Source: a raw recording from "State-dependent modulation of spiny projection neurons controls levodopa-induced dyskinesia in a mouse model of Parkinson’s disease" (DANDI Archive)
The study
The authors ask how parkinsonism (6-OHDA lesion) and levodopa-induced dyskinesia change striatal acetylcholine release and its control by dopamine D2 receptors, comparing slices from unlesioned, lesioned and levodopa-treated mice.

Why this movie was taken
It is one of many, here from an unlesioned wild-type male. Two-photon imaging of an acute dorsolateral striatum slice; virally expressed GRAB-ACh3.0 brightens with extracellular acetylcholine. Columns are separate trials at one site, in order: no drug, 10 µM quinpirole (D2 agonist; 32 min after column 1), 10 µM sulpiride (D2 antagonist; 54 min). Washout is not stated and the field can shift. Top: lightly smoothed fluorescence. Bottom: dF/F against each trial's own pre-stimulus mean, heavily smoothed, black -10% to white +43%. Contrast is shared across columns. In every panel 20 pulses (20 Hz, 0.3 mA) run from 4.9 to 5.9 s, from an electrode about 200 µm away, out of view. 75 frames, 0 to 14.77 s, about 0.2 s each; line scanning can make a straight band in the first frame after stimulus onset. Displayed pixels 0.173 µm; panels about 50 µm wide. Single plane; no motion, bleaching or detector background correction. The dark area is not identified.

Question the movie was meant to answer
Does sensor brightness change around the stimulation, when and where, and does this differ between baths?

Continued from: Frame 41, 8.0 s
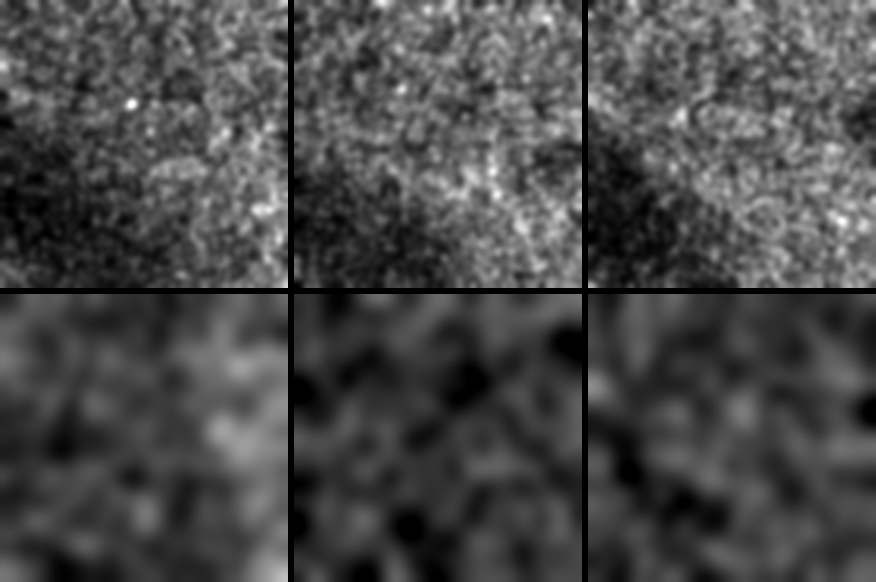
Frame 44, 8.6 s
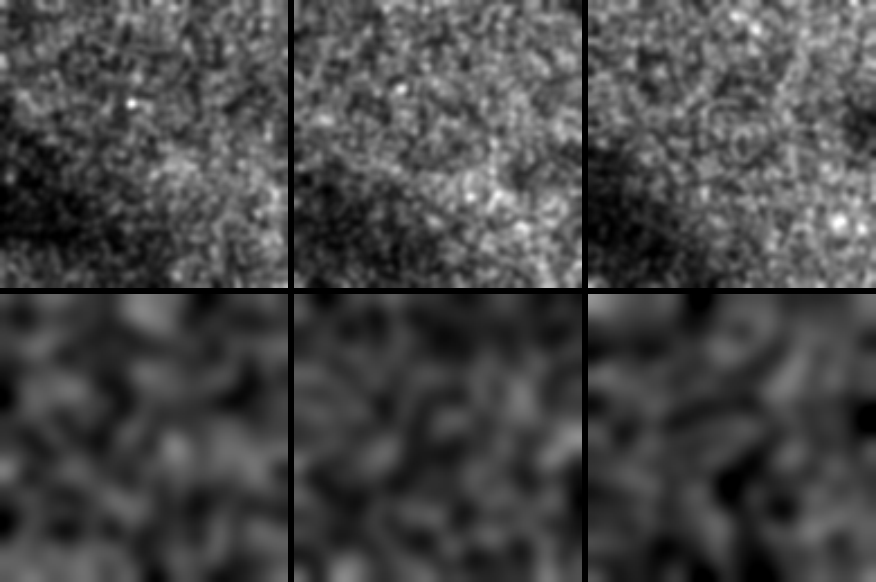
The neuropil is nearing rest in all three trials about 2.7 s after the train, with the drug-free trial still slightly raised. GRAB-ACh3.0 there dims to about 2% at 8.2 s, brightens to nearly 4% at 8.4 s as a broad band away from the dim region, then returns to a patchy 2 to 3% by 8.6 s. Such swings within single frames resemble the noise this trial already showed before the pulses, so they are not separate bursts of release. The average of the three frames nevertheless stays above the pre-stimulus level, as it has since 6.8 s. A little extra interneuron activity after the suppression could hold it there, and so could slow focal drift.

With sulpiride, the sensor is within about 2% of baseline, so the evoked response appears essentially over: lifting the brake enlarged the response but did not leave the neuropil in a lasting high-acetylcholine state relative to its own baseline. Quinpirole is similarly low.

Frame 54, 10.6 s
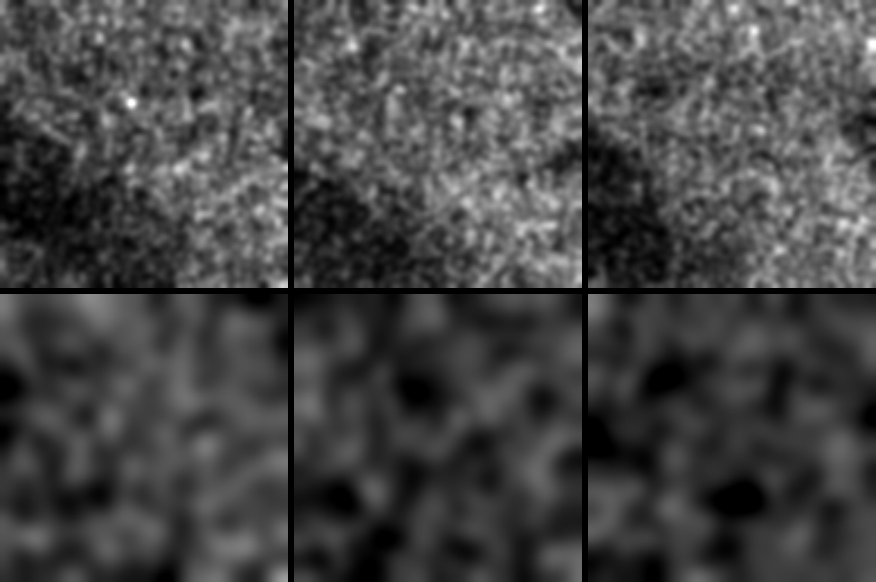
The neuropil stays near rest in all three trials up to 4.7 s after the train, with no second wave of acetylcholine. Under sulpiride, GRAB-ACh3.0 reaches its own baseline by about 9.4 s and then fluctuates around it, so the enlarged response was transient even with D2 receptors blocked: cholinesterase and sensor unbinding have caught up with release. Quinpirole is similarly flat.

The drug-free neuropil is the least settled, averaging nearly 3% above its baseline. Bright patches at 8.8 and 9.4 s lie at the spot that responded most strongly to the train, and another appears close by at 10.2 s with a diffuse surround, gone by 10.6 s. Recurrence at a strongly responsive spot suggests small local releases from cholinergic axons there, but each patch fades largely within a frame or two, which is quick for the sensor, so momentary focus changes at a bright structure remain possible. At 10.6 s that trial is still broadly a little brighter than the others. Low-level extra interneuron activity or slow focal drift would both look like this.

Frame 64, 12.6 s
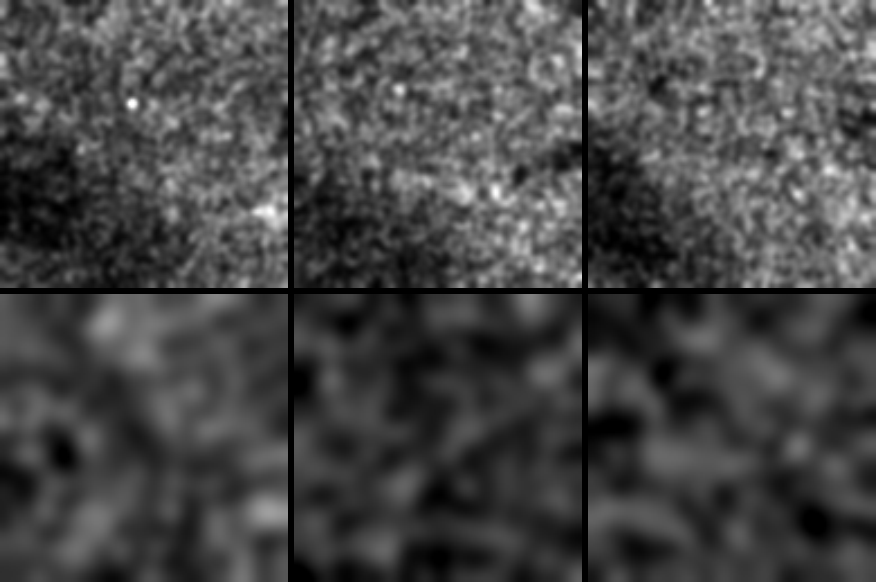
The neuropil remains near rest in the quinpirole and sulpiride trials almost seven seconds after the train, so neither bath shows delayed acetylcholine release.

The drug-free trial stays unsettled and averages nearly 3% above its baseline. GRAB-ACh3.0 rises to about 5% at 11.0 s and then declines over successive frames to under 1% by 11.8 s, a pace compatible with a small release followed by sensor unbinding. Its brightest patches, including a central one at 11.6 s, do not stay in one place during this decline, which argues for noise on top. The field is broadly brighter again at 12.6 s, about 4%, and falls between; the patch near the field's edge then coincides with a bright structure in the raw fluorescence, which probably moved into focus.

The weak overall elevation keeps returning. Relief from the D2 brake alone should only restore the pre-stimulus level; exceeding it would need rebound firing of interneurons. Slow focal drift remains a simpler explanation for this late stretch.

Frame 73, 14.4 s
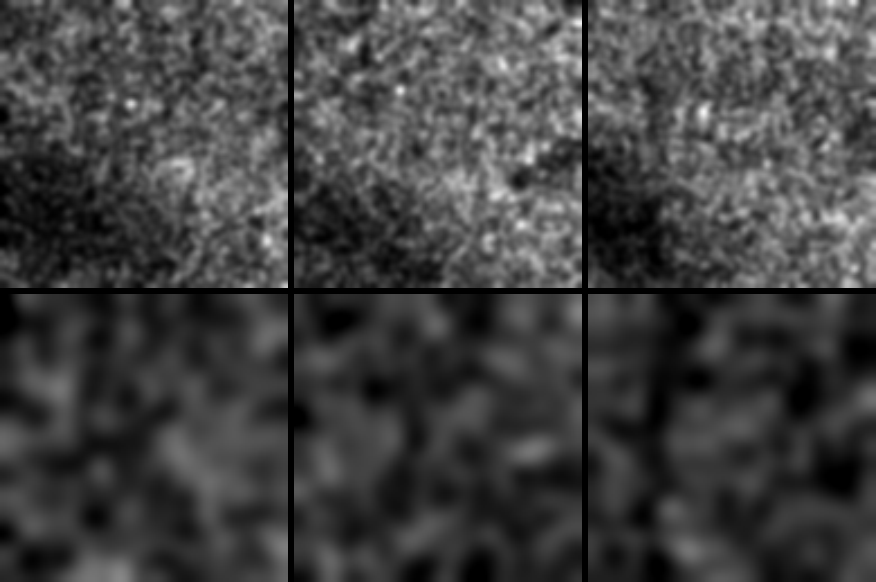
The neuropil ends the recording near rest in all three baths, 8.5 s after the train, with no sustained late acetylcholine release. In the drug-free trial, the weak elevation comes and goes around 2% and is only 1% at 14.4 s, so any rebound firing of interneurons is small. The best candidate for a local event is an elongated GRAB-ACh3.0 patch at 14.0 s. It lies on sensor-rich neuropil, at the spot that responded most strongly to the train, and it fades over 14.2 and 14.4 s at about the pace expected of the sensor. A small spontaneous release from a cholinergic axon is therefore plausible, though it is a single event barely clear of the noise.

Quinpirole's small bright spot sits beside the cleft, and sulpiride's dark band follows a dim strip in the raw fluorescence, so tissue shift is likelier than transmitter change.

Across these single trials, quinpirole weakened evoked acetylcholine from the start and sulpiride prolonged it, as expected if D2 receptors restrain release. Resting levels remain unknown.

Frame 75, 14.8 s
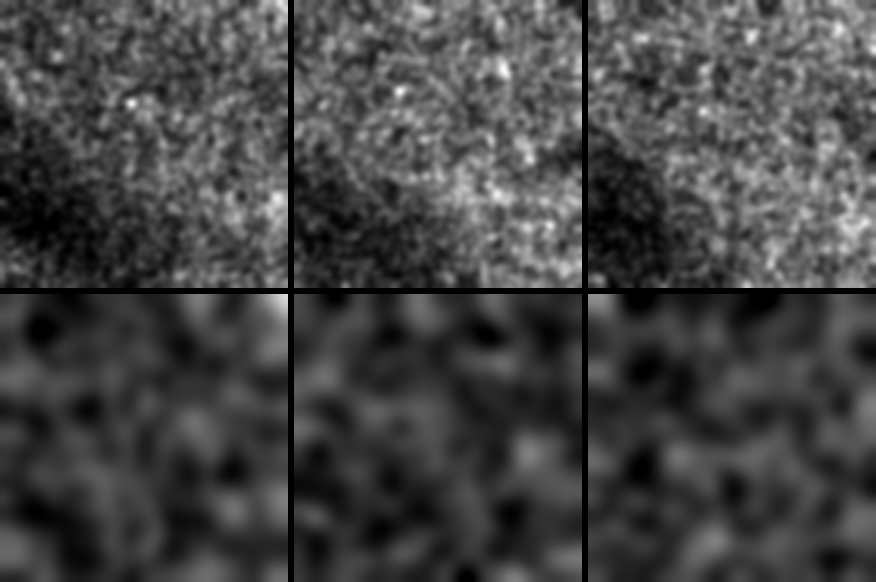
The neuropil finishes the recording near rest in all three baths, with no sustained acetylcholine release. The drug-free trial's weak elevation appears once more: GRAB-ACh3.0 brightens broadly to nearly 4% at 14.6 s, then drops to about 1% by 14.8 s. So fast a loss across the field favours noise or focal movement over interneuron rebound firing. The patch I thought might be lingering after a small release is gone by 14.6 s, completing a decay of about half a second, as a small local release would, although one faint event cannot be told from chance.

Sulpiride's dark band disappears within one frame, and quinpirole's bright spot beside the cleft vanishes and then returns as the cleft's outline changes. Both fit tissue shift better than changing transmitter.

The stimulus response is therefore the only conclusive acetylcholine event here. Its weakening by quinpirole and prolongation with sulpiride fit D2 restraint of release, but single trials in a fixed order cannot exclude drift or incomplete washout.

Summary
Cholinergic interneuron axons fill striatal neuropil, and acetylcholine reflects the balance between their release and cholinesterase. From other work, dopamine inhibits these neurons and acetylcholine signals through D2 receptors [PMC10511323]. Before the pulses (0 to 4.8 s), GRAB-ACh3.0 only flickered, with two one-frame drug-free brightenings of about 3% (1.4 and 4.6 s). Steady tonic release would look the same.

At 5.0 s the drug-free and sulpiride neuropil brightened by over 20% within one frame, consistent with near-synchronous release from many varicosities. Quinpirole allowed about 7%, rising to a peak of 14% at 5.2 s. The drug-free signal then fell while pulses continued, to 13% at 5.4 s and 7% at 5.6 s, below quinpirole's 10%, whereas under sulpiride it was still 19% at 5.8 s. This fits dopamine recruiting a D2 brake during the train. Because drug-free fell below quinpirole, depletion or muscarinic autoreceptors probably contribute too. Movement was too small to explain it.

After the train, the sulpiride signal declined to 11% at 6.4 s and about 2% by 8 s. The drug-free signal bottomed near 1% at 6.6 s, then averaged about 4% from 6.8 to 8.0 s and 2 to 3% later: a possible small rebound, not established.

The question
Largely answered for these trials. Sensor brightness clearly rises with stimulation: flat at 4.8 s, broadly raised at 5.0 s, apart from an edge strip probably scanned before the first pulse. Patches rearrange from frame to frame, but averaged over the train the strong and weak areas match between the drug-free and sulpiride trials once their 3 µm offset is allowed for, so response strength has a stable local pattern; denser release and more responsive sensor would look alike. The baths differ: quinpirole's response is weak from the start (5.0 s) and peaks later, while sulpiride's begins like drug-free but lasts longer (5.2 to 6.6 s). A second unlesioned mouse shows the same order and the same drug-free fall. In three lesioned recordings, two of them after levodopa, no-drug and sulpiride responses run close together, as expected if endogenous dopamine supplies the brake. Fixed drug order, uncertain washout and a slightly different plane for quinpirole still limit a causal answer. Resting acetylcholine cannot be compared.

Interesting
1. Sulpiride does not clearly enlarge the first response here (5.0 s), but sustains it. Resting D2 tone may be low, with the brake engaging during the train. Against this, a single-pulse recording from another unlesioned mouse gives about 10% with sulpiride and 3% without drug, so resting tone may vary. Confidence is low. Test with single pulses versus trains in the same slice, interleaved, imaging dopamine alongside.

2. Drug-free brightness falls during the train (time constant about 0.5 s from 5.2 s) faster than under sulpiride afterwards (about 0.8 s), and ends below quinpirole. Release may nearly stop after the first pulses, through more than D2 receptors. Confidence is moderate, since another unlesioned mouse repeats both features. Test by varying pulse number and blocking dopamine release or muscarinic autoreceptors.

3. After its low at 6.6 s, the drug-free signal rises again (6.8 to 8.0 s), mostly where the evoked response was strongest. Interneurons may rebound after suppression, or focus may drift. Confidence is low. Test by recording interneurons during the same train, with a second non-responding fluorophore to track focus.

